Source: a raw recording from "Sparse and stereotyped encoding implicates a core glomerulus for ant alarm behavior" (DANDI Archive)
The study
The authors image odour-evoked calcium in the antennal lobe, the brain's first smell centre, of living clonal raider ants (Ooceraea biroi). They ask how alarm pheromones are represented across its glomeruli and how alike this is between individuals. General odorants and a paraffin oil control were also given.

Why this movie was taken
It is one recording of many, from the general odorant experiment, and was not chosen for what it shows. A 60-day-old worker expresses GCaMP6s in olfactory sensory neurons (ObirOrco-QF2, 15xQUAS-GCaMP6s; also ie1-DsRed); brighter means more calcium. Right antennal lobe, two-photon; up is lateral, right is anterior, though the picture may be rotated or mirrored. 48% 3-hexanone is given from 2.3 to 7.3 s. Left: fluorescence, dim planes brightened. Right: largest dF/F among planes against the first two volumes, black 0% or less, white +341%; falls are not shown, and movement or depth drift can cause speckle, patches or bright edges. Maximum projection of 8 of 33 planes (35-140 µm deep, 15 µm apart), so depth is lost. Sideways shifts were corrected per plane; bleaching was not. 40 volumes, about 1.2 s apart, 0-47.18 s; 0.385 µm per pixel.

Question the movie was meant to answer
Does fluorescence in the antennal lobe change around the 3-hexanone stimulus, and if so where, when and for how long?

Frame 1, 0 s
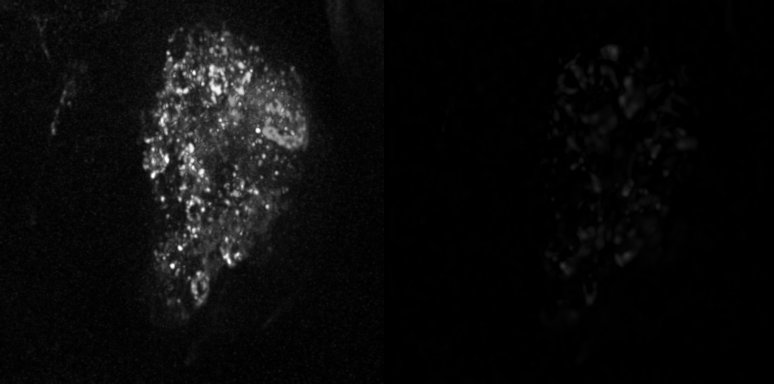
The antennal lobe is resting before odour arrives, and the fluorescence maps the axon terminals of Orco-expressing olfactory sensory neurons. These neurons have their cell bodies in the antenna. In insects generally, neurons sharing a receptor converge on the same glomerulus, where they contact projection neurons and local interneurons; clonal raider ants have roughly 500 glomeruli. Odorant opens receptor–Orco channels, spikes travel down the axons, and calcium enters the terminals to drive transmitter release. GCaMP6s reports that presynaptic calcium, rising quickly but decaying slowly; projection neurons and interneurons are not labelled. The experiment asks which glomeruli 3-hexanone recruits, and for how long.

Resting fluorescence already outlines the lobe, with rounded and ring-like profiles that are probably glomeruli whose terminals lie densely at the rim, and a larger, smoother area at one side. The many bright specks may be axon swellings or clumped indicator, so they need not mean active terminals. No glomerulus stands out in the change map, which shows only faint scattered patches. Because this volume forms half of its own baseline, those patches mark small differences between the first two volumes: slight movement, noise or perhaps spontaneous firing. The lobe is therefore at baseline, with odour onset about two volumes away.

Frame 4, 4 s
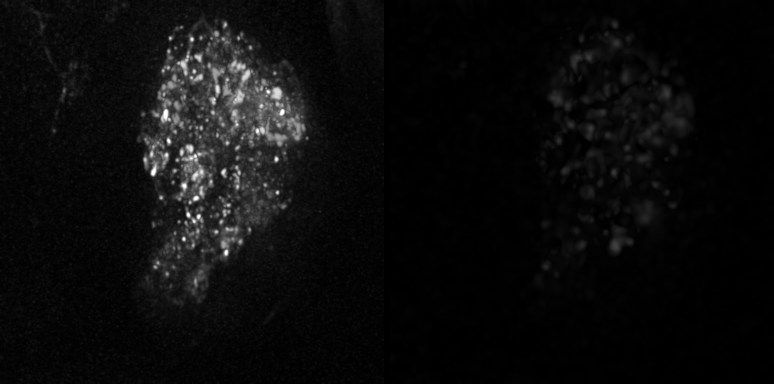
The sensory terminals may be starting to respond to 3-hexanone, but the rise is still weak. At the first volume clearly inside the odour pulse, the change map shows slightly broader, stronger patches in the large smooth area and in a few rounded spots toward the narrow end of the lobe. The volume around odour onset showed almost nothing there. If real, this is presynaptic calcium entering as receptor–Orco currents drive spikes, with about a second for odour delivery and indicator rise.

The lobe is also shifting in depth: a ring-like profile near the narrow end has faded and others have changed shape, some before the odour arrived. The present view closely resembles the volume before onset, yet the patches are stronger than they were then, so motion alone is a less complete explanation. The scattered patches noted at 0 s now look mostly like this movement rather than spontaneous firing. Persistence in the same glomeruli would support an odour response.

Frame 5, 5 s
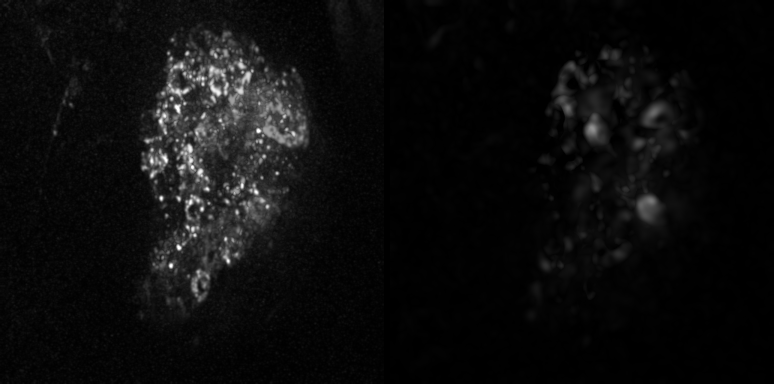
The sensory neurons now appear to be responding to 3-hexanone in a small set of glomeruli. About 2.5 s into the pulse, two compact, rounded areas rise well above the rest of the lobe in the change map, one in the broad part and one toward the narrow end. Both lie over diffuse, glomerulus-like patches of terminals. One of them was already a faint smear at 4 s, so presynaptic calcium is probably building there as spikes continue to arrive. These two may simply receive the most sensitive or fastest receptor types, rather than the only ones: at this concentration 3-hexanone can excite large parts of the clonal raider ant lobe, especially in younger workers (PMC11265976).

A curved patch in the large smooth area and a broken ring at the opposite edge are less certain, because the lobe is still changing depth: the ring-like profile near the narrow end is visible again. The strongest 4 s patch near that end has faded, so it may have been movement rather than odour response. Persistence of the two rounded spots would be the better test.

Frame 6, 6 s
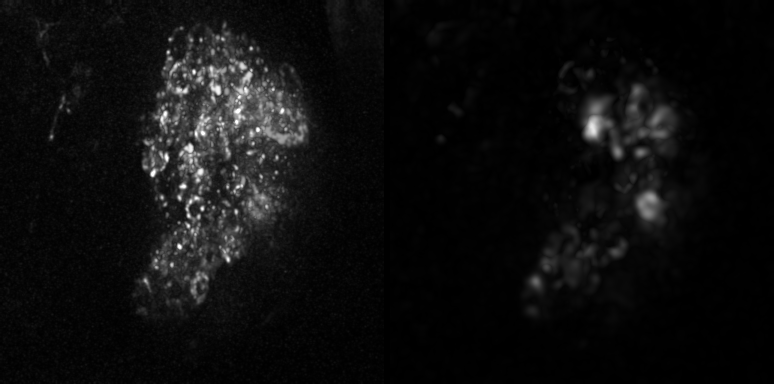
The response to 3-hexanone is strengthening and spreading while the odour is still on. Both rounded spots have passed the persistence test set at 5 s, so they are probably activated glomeruli. The one in the broad part has about doubled and become the strongest signal in the lobe, while the one toward the narrow end has grown by about half; both now also brighten in the fluorescence itself. Continued spiking probably keeps calcium entering these terminals, and GCaMP6s's slow decay lets the signal add up.

Several neighbouring patches have joined between the broad-part spot and the large smooth area, where the curved patch from 5 s also persists. These may be glomeruli whose receptors respond more weakly or later to this high concentration.

Terminals across the narrow end are also starting to rise together. Patches above 30% cover about a third of it, against almost none at 5 s, and a small pair of spots has appeared at its very tip, where the fluorescence has roughly doubled. Ring-like profiles there have shifted, so single patches are uncertain, but so broad a rise during the pulse makes recruitment likelier than movement alone. The broken ring at the opposite edge has largely faded, so it was probably movement.

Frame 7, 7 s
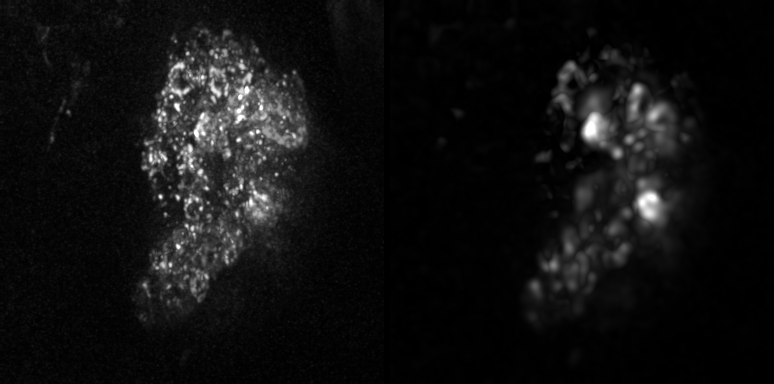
Calcium in the most responsive sensory terminals is still climbing almost five seconds into the pulse, just before the odour ends. The glomerulus toward the narrow end has brightened sharply and now rivals the one in the broad part. Both stand out in the fluorescence itself, which makes a pure baseline artefact unlikely. Sustained receptor current probably keeps these axons firing, although GCaMP6s accumulation could also prolong the rise. The narrow-end glomerulus has a dimmer centre, consistent with terminals concentrated around its rim.

The curved patch and its elongated neighbour by the large smooth area have strengthened in place, so they are probably weaker responders. The patches between them and the broad-part glomerulus look more beaded than at 6 s but are brighter overall, so some of them are probably responding too.

Recruitment has also widened across the narrow end. Patches above 30% now cover about two thirds of it, and the fluorescence there is more than a third above rest. The resting profiles changed shape again, so the outlines of single glomeruli are unreliable, but the region as a whole is brightening. Rings at the opposite edge also grew; they come and go with the lobe's depth and are more likely movement.

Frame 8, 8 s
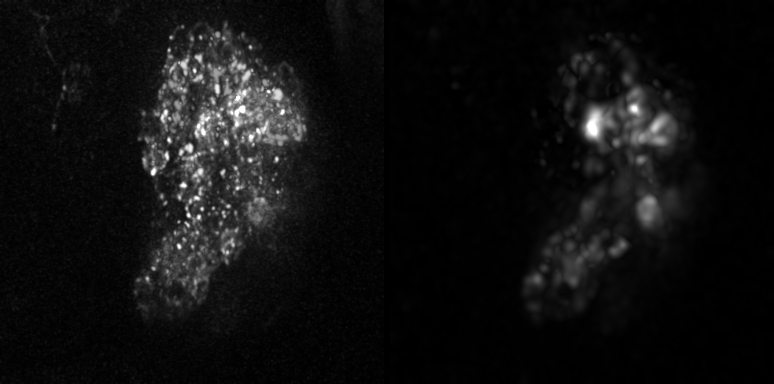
The two strongest glomeruli seem to diverge about a second after the odour command ended. Terminals in the broad-part glomerulus hold their high calcium, whereas the narrow-end glomerulus has dropped to a moderate level in both the fluorescence and the change map. Its sensory neurons may have stopped firing sooner, through faster odour unbinding, receptor adaptation or presynaptic inhibition. However, so large a fall within one volume is quick for GCaMP6s, and its ring-like profile has become a smooth oval, so a depth shift probably exaggerates it.

The curved patch and its elongated neighbour by the large smooth area stay strong, and signal fills the gap toward the broad-part glomerulus more fully than at 7 s. Lingering odour or slower-responding receptors could sustain this rise.

The narrow end of the lobe keeps its broad, moderate signal, including the pair of spots at its tip, although the resting profiles changed across the lobe. Persistence through such a depth shift supports calcium entry into many terminals there. The rings at the opposite edge have faded again, fitting movement better than odour response.

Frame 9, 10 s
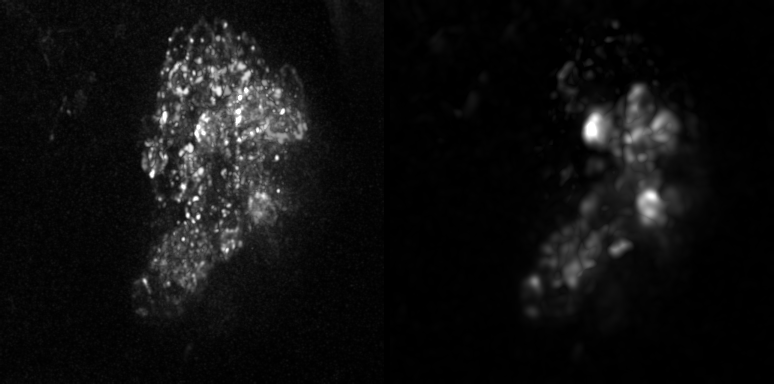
Calcium remains high in both strongest glomeruli more than two seconds after the odour command ended, so their terminals have not yet recovered. The narrow-end glomerulus has brightened again, with its dimmer centre and bright rim restored, while the broad-part one stays near the top of the scale and looks fuller and rounder. A drop and rebound within two volumes, with no new stimulus, fits the lobe moving out of and back into the sampled planes. The divergence I described at 8 s was therefore probably movement rather than earlier silencing of these neurons.

The weaker responders by the large smooth area persist, and the elongated one has lost its hot spot and become more diffuse. The patches linking them to the broad-part glomerulus are as bright as at 8 s, which supports weak responders there.

The broad response in the narrow end is the strongest so far, averaging about 50% above baseline, with the spots at its tip clear in the fluorescence. 3-hexanone has therefore probably recruited many glomeruli weakly as well as a few strongly.

Slow GCaMP6s decay probably explains part of the persistence; lingering 3-hexanone, with continued firing, could supply the rest.

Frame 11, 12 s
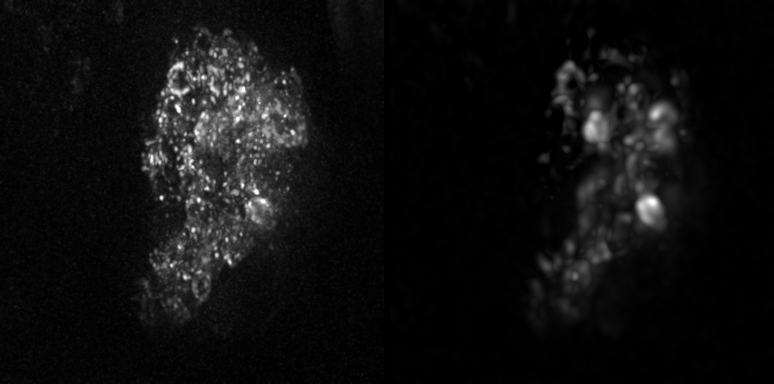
Presynaptic calcium stays high almost five seconds after the odour command ended, so the sensory terminals still have not recovered. The narrow-end glomerulus holds its signal and, by 12 s, has a sharper bright rim in both the fluorescence and the change map. The broad-part glomerulus was still near its peak a volume earlier, then fell abruptly to a moderate level. Its terminals may be starting to clear calcium, but the resting profiles across the lobe changed in that same volume, so a depth shift probably accounts for some of the fall.

The curved patch by the large smooth area has brightened again, so the slight dimming at 10 s was probably not early decay. Patches between it and the broad-part glomerulus have broken into speckle. Rings at the opposite edge have returned, as at 5 and 7 s, which fits repeated lobe movement rather than late recruitment. Lingering odour and slow GCaMP6s decay both remain plausible causes of the persistence.

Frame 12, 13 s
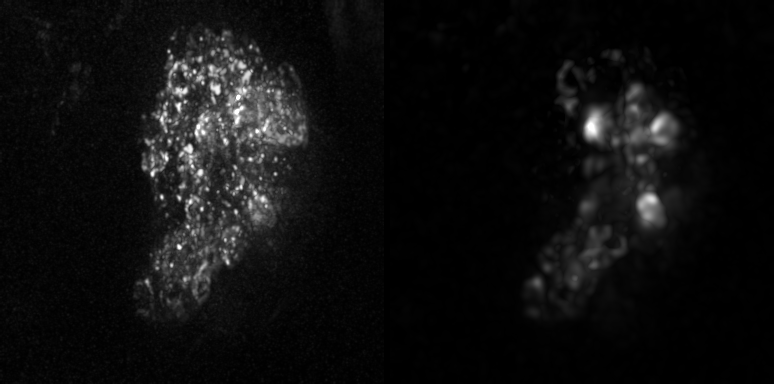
The sensory terminals in both strongest glomeruli still hold high calcium about six seconds after the odour command ended. The broad-part glomerulus has rebounded, brightest along one side, so the lobe moving in depth explains much of the 12 s dip. It has not quite regained its 7 to 11 s level, however, so its terminals may be starting to clear calcium slowly. The narrow-end glomerulus has dimmed modestly and its rim is less sharp, but the change is no larger than its earlier swings.

By the large smooth area, the curved patch and its elongated neighbour now look like two parts of one ring-like profile. They may therefore be terminals around a single glomerulus's rim rather than two separate weak responders, though two adjacent glomeruli remain possible.

Rings at the opposite edge have faded again, as expected if different planes of resting terminals are being sampled. In the narrow end the outlines have changed, but the broad signal continues at much the level of 12 s and the spots at the tip are still raised, so the weak responders there remain active or slow to recover.

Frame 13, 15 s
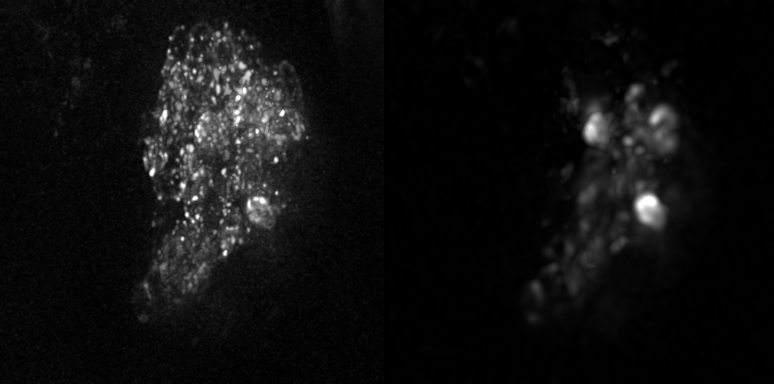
The narrow-end glomerulus still shows very high presynaptic calcium more than seven seconds after the odour command ended, while other responders are starting to recover. Its signal has climbed to the top of the scale, its rim crisp again in the fluorescence itself, so its modest dimming at 13 s was not calcium clearance. The broad-part glomerulus has lost its hottest edge and has fallen to about three quarters of its 7 to 10 s level, in the fluorescence as well as the change map. Its terminals are probably clearing calcium, since this continues a decline that began at about 11 s. The two have also swung separately with no new stimulus, which would fit lobe movement carrying them differently through widely spaced planes.

The broad signal in the narrow end has weakened too, from about 50% above baseline at 10 s to about 30%, probably as weakly driven axons fall silent.

The narrow-end glomerulus's persistence now seems long for GCaMP6s decay alone, so lingering 3-hexanone or continued receptor current is probably still driving its axons.

By the large smooth area, the curved patch persists as an arch, while a separate diffuse patch lies below it. That weakens the single-ring reading from 13 s and makes two adjacent glomeruli more likely.

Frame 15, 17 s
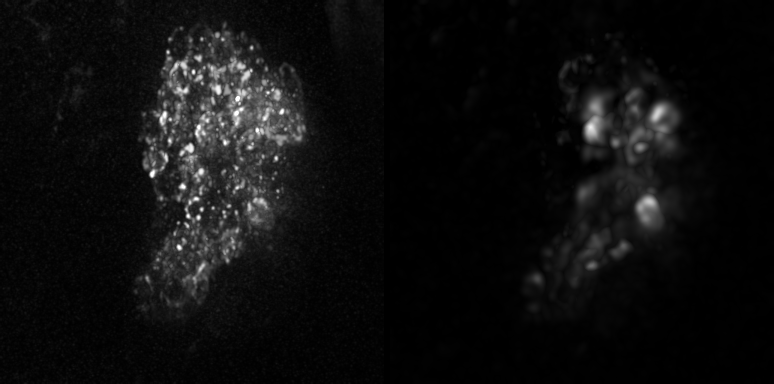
Presynaptic calcium stays raised in the same glomeruli almost ten seconds after the odour command ended, but most responders are now recovering. The broad-part glomerulus is down to about two thirds of its peak, continuing the gradual fall seen since about 11 s, and the broad signal in the narrow end is down to little more than half of its 10 s level. Different regions falling together, through repeated changes of view, fit fewer spikes and calcium clearance better than movement alone.

The narrow-end glomerulus stayed at the top of the scale for another volume, then fell to a moderately high level as its bright rim softened. Resting profiles changed in that same volume, and a similar fall at 8 s reversed, so a depth shift probably contributes.

A faint haze beside the broad-part glomerulus has become a distinct second patch. This is probably an adjacent responding glomerulus brought into the sampled planes, rather than late recruitment.

By the large smooth area, the arch has rounded into a nearly closed rim around a dimmer centre, and the diffuse patch below it has faded. Their separate changes further support two adjacent glomeruli.

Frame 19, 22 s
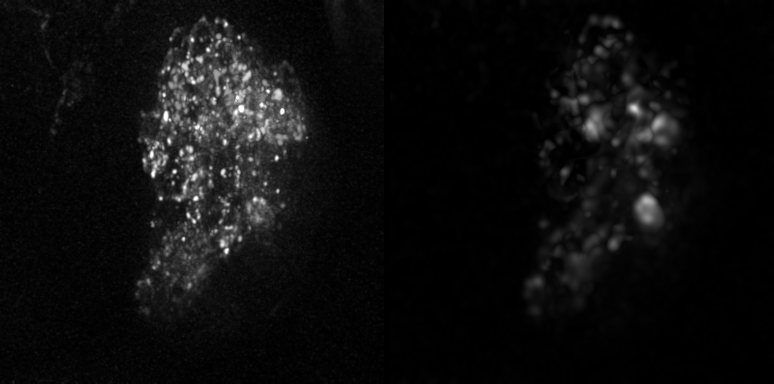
The broad-part glomerulus has recovered about halfway, almost fifteen seconds after the odour command ended, though its terminals are still well above baseline. Its fall has been gradual since about 11 s, and it is dimmer at 21 s than at 18 s, when the lobe presented similar profiles. Fewer spikes and calcium extrusion would explain so steady a decline; depth drift adds swings on top. The broad signal in the narrow end has likewise sunk to about half its peak.

The narrow-end glomerulus behaves differently. It reversed its 17 s fall, returning to its highest value yet at 19 s before dropping back to a moderately high level, so that fall was probably not calcium clearance. The second patch beside the broad-part glomerulus vanished and partly returned, fitting its entry into and exit from the sampled planes.

The rim by the large smooth area persisted until 21 s, then dimmed. Widespread speckle and a small hot spot near it appeared as resting profiles shifted, so they are weak evidence for new recruitment.

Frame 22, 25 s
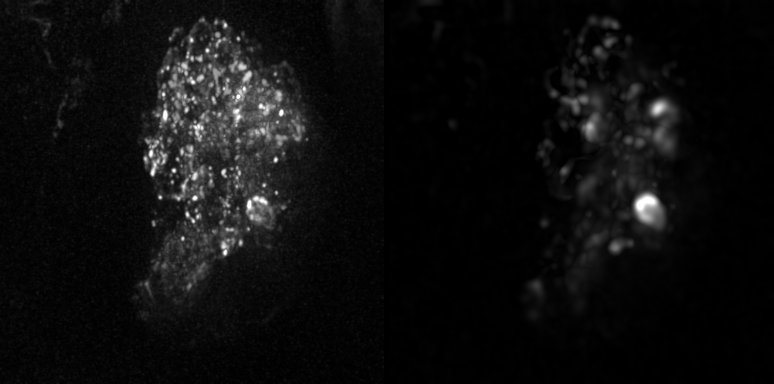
The narrow-end glomerulus still holds very high presynaptic calcium almost eighteen seconds after the odour command ended, whereas the broad-part glomerulus is recovering. The narrow-end signal sank at 23 and 24 s, then jumped to the top of the scale at 25 s as its bright rim returned in the fluorescence itself. In that same volume, the rounded profile by the large smooth area became an arch with a diffuse patch below, much as at 15 s. The rebound is therefore best explained by the lobe moving back to a similar depth there, not renewed firing.

The comparison with 15 s is only rough, because resting profiles elsewhere in the lobe differ. Even so, the broad-part glomerulus has fallen to little more than half its 15 s level, while the narrow-end one is nearly unchanged, in line with the steady decline already under way. The two receptor populations may differ in odour affinity or adaptation, with continued firing sustaining the narrow-end terminals.

The hot spot noted at 22 s faded and disappeared, while a small patch beside the narrow-end glomerulus, seen several times since 8 s, flared and weakened. Neither shows convincing new recruitment.

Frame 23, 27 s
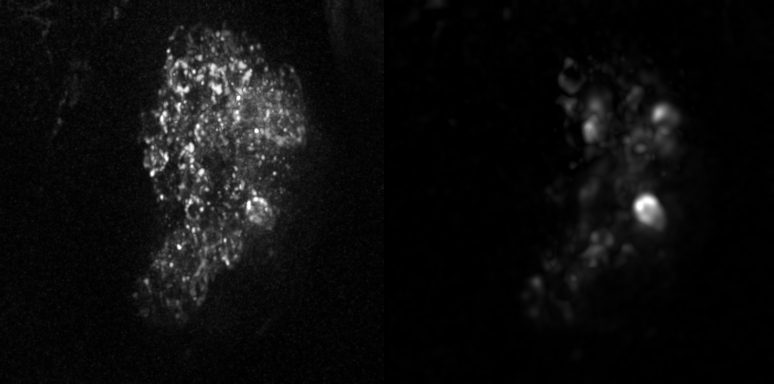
Presynaptic calcium in the narrow-end glomerulus remains near the top of the scale, almost twenty seconds after the odour command ended. The signal holds even though resting profiles shifted across much of the lobe, and its bright rim and dimmer centre are still clear in the fluorescence. Its terminals therefore probably still carry high calcium, more than slow GCaMP6s decay readily explains; lingering 3-hexanone or lasting receptor current could keep these axons firing.

This view closely matches that at 19 s, which makes recovery easier to judge. Between them the broad-part glomerulus has lost about a third of its signal and the narrow-end one about a fifth or less. Both populations are therefore probably clearing calcium, the broad-part one faster. The diffuse second patch beside the broad-part glomerulus is about as strong as at 25 s. By the large smooth area, the arch and the patch below it have dimmed, which could be partial recovery or the depth shift.

A ring at the lobe's edge and others in the narrow end match newly visible resting rings, so they are poor evidence for late recruitment.

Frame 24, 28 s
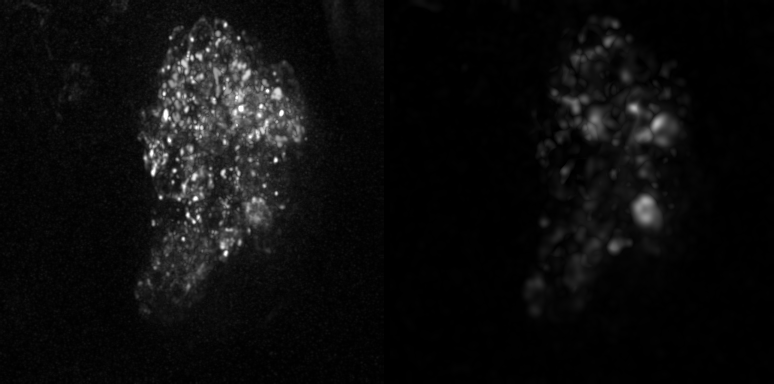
The fall in the narrow-end glomerulus is probably not recovery, because the whole lobe has shifted again. About 21 s after the odour command ended, its signal has dropped from near the top of the scale to a moderately high level within one volume. Its brighter rim and dimmer centre remain, so its terminals probably still hold raised calcium. Resting profiles changed across the lobe in the same step, and speckle spread through the broad part, much as described at 22 s. Similar falls have reversed before.

The broad-part glomerulus and the patch beside it have merged into one dimmer, diffuse area. Further calcium clearance is possible, but blurring by the depth shift is as likely.

By the large smooth area, the arch persists, so those terminals are probably still active or slow to clear calcium. A hot spot has reappeared near it, as at 22 s; its return with the speckle suggests resting terminals re-entering the sampled planes rather than late recruitment.

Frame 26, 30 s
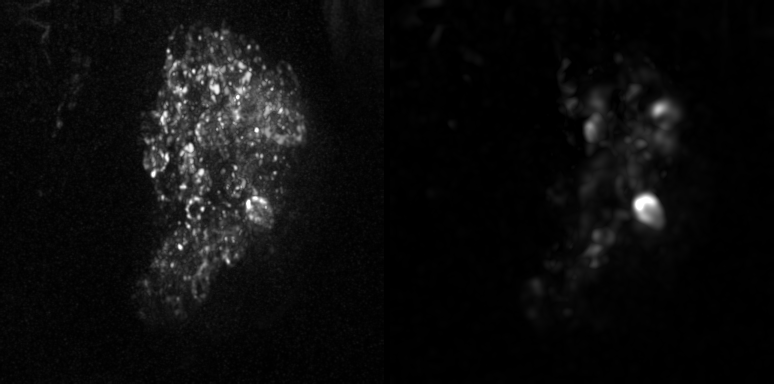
The narrow-end glomerulus still holds very high presynaptic calcium almost 23 s after the odour command ended. Its signal rose slightly at 29 s, then jumped to the top of the scale at 30 s as its bright rim sharpened in the fluorescence itself. The 28 s fall was therefore not recovery, and the lobe has probably moved back in depth.

This view may lie close to the baseline depth: a resting ring is distinct beside the narrow-end glomerulus yet causes little change signal, and most of the broad-part speckle has cleared. The surviving signals are therefore more trustworthy, and such lasting calcium favours lingering 3-hexanone or continued receptor current over GCaMP6s decay alone.

The broad-part glomerulus has separated again into a compact, moderate oval with a fainter patch above, so its 28 s merging was probably depth blur; it remains partly recovered. By the large smooth area, the arch has narrowed to one bright side, while the hot spot had already faded by 29 s, arguing against late recruitment there.

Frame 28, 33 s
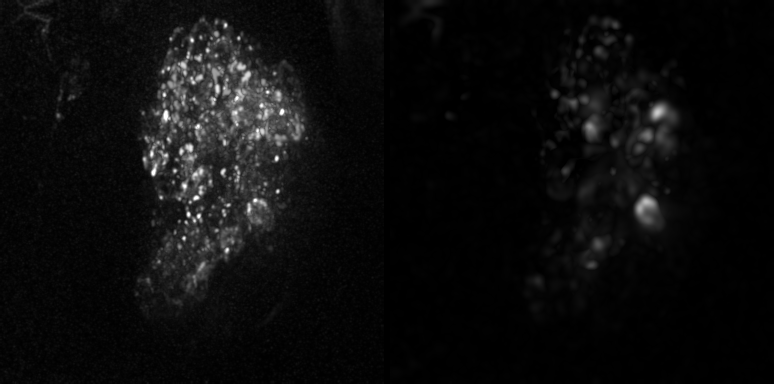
Presynaptic calcium in the narrow-end glomerulus is still clearly raised about 25 s after the odour command ended, and may be starting to ease. Between 30 and 31 s the resting profiles stayed similar while its brightest rim shrank slightly, which could be early calcium clearance, though the change is within its earlier swings. The larger drop at 33 s is weaker evidence: the resting ring beside it has disappeared and speckle has spread through the broad part, as at 22 and 28 s, so the lobe has probably moved in depth again.

The broad-part glomerulus keeps its moderate signal, with little further recovery. By the large smooth area, the compact bright spot and the separate patch below it persist, so those terminals also probably remain above baseline. Two small round spots inside a faint ring nearby appeared together with the speckle, more likely resting terminals entering the sampled planes than newly recruited ones.

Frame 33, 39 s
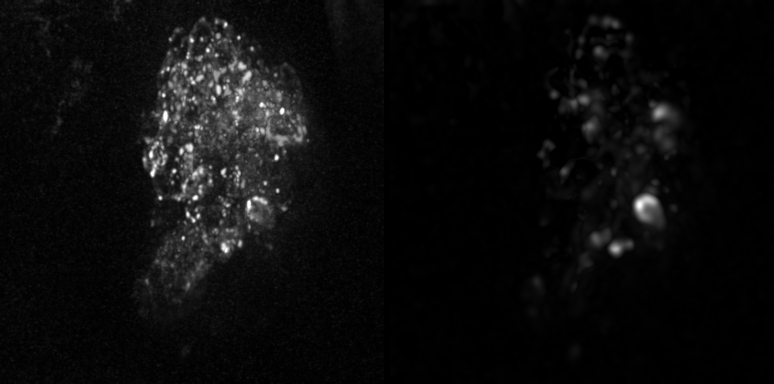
The narrow-end glomerulus still holds strongly raised presynaptic calcium about 31 s after the odour command ended. Its signal returned to the top of the scale at 34 s, sank through 38 s, then rebounded at 39 s as its bright rim sharpened in the fluorescence. The possible easing at 33 s was therefore not lasting clearance, and movement in depth best explains these swings, since speckle across the broad part was strong at 36 s and weaker by 39 s.

The broad-part glomerulus is about a quarter fainter at 39 s than at 34 s, so its terminals are probably continuing to clear calcium, although resting profiles elsewhere differed. The arch by the large smooth area has changed little, while the patch below it has faded slightly. Recovery thus seems uneven between receptor populations.

A small cluster beside the narrow-end glomerulus reappeared at 36 s and persisted, with a neighbour brightening at 39 s. The same cluster has come and gone since about 8 s, and bright specks emerged there in the fluorescence during the shift, so terminals moving in and out of the sampled planes are likelier than late recruitment.

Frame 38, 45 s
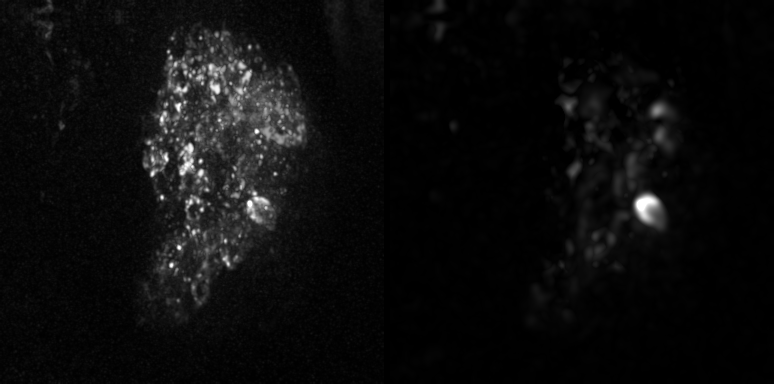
The narrow-end glomerulus still carries very high presynaptic calcium about 37 s after the odour command ended. Its signal sank from 39 to 42 s, partly recovered at 44 s, then jumped to the top of the scale at 45 s as its rim sharpened in the fluorescence. Resting profiles changed across the lobe in that last step and speckle that had spread at 40 s was sparse, so a return in depth explains the jump better than renewed firing. Peaks this high, this late, fit lingering 3-hexanone or lasting receptor current, though movement may inflate them.

The broad-part glomerulus is now only a faint, diffuse patch, consistent with its terminals having cleared most of their calcium, although the present depth may also hide it. By the large smooth area, the arch and lower patch have separated again and are weaker than the narrow-end signal but still raised.

The cluster beside the narrow-end glomerulus dimmed, briefly returned at 44 s and has vanished, further weakening the case for late recruitment there.

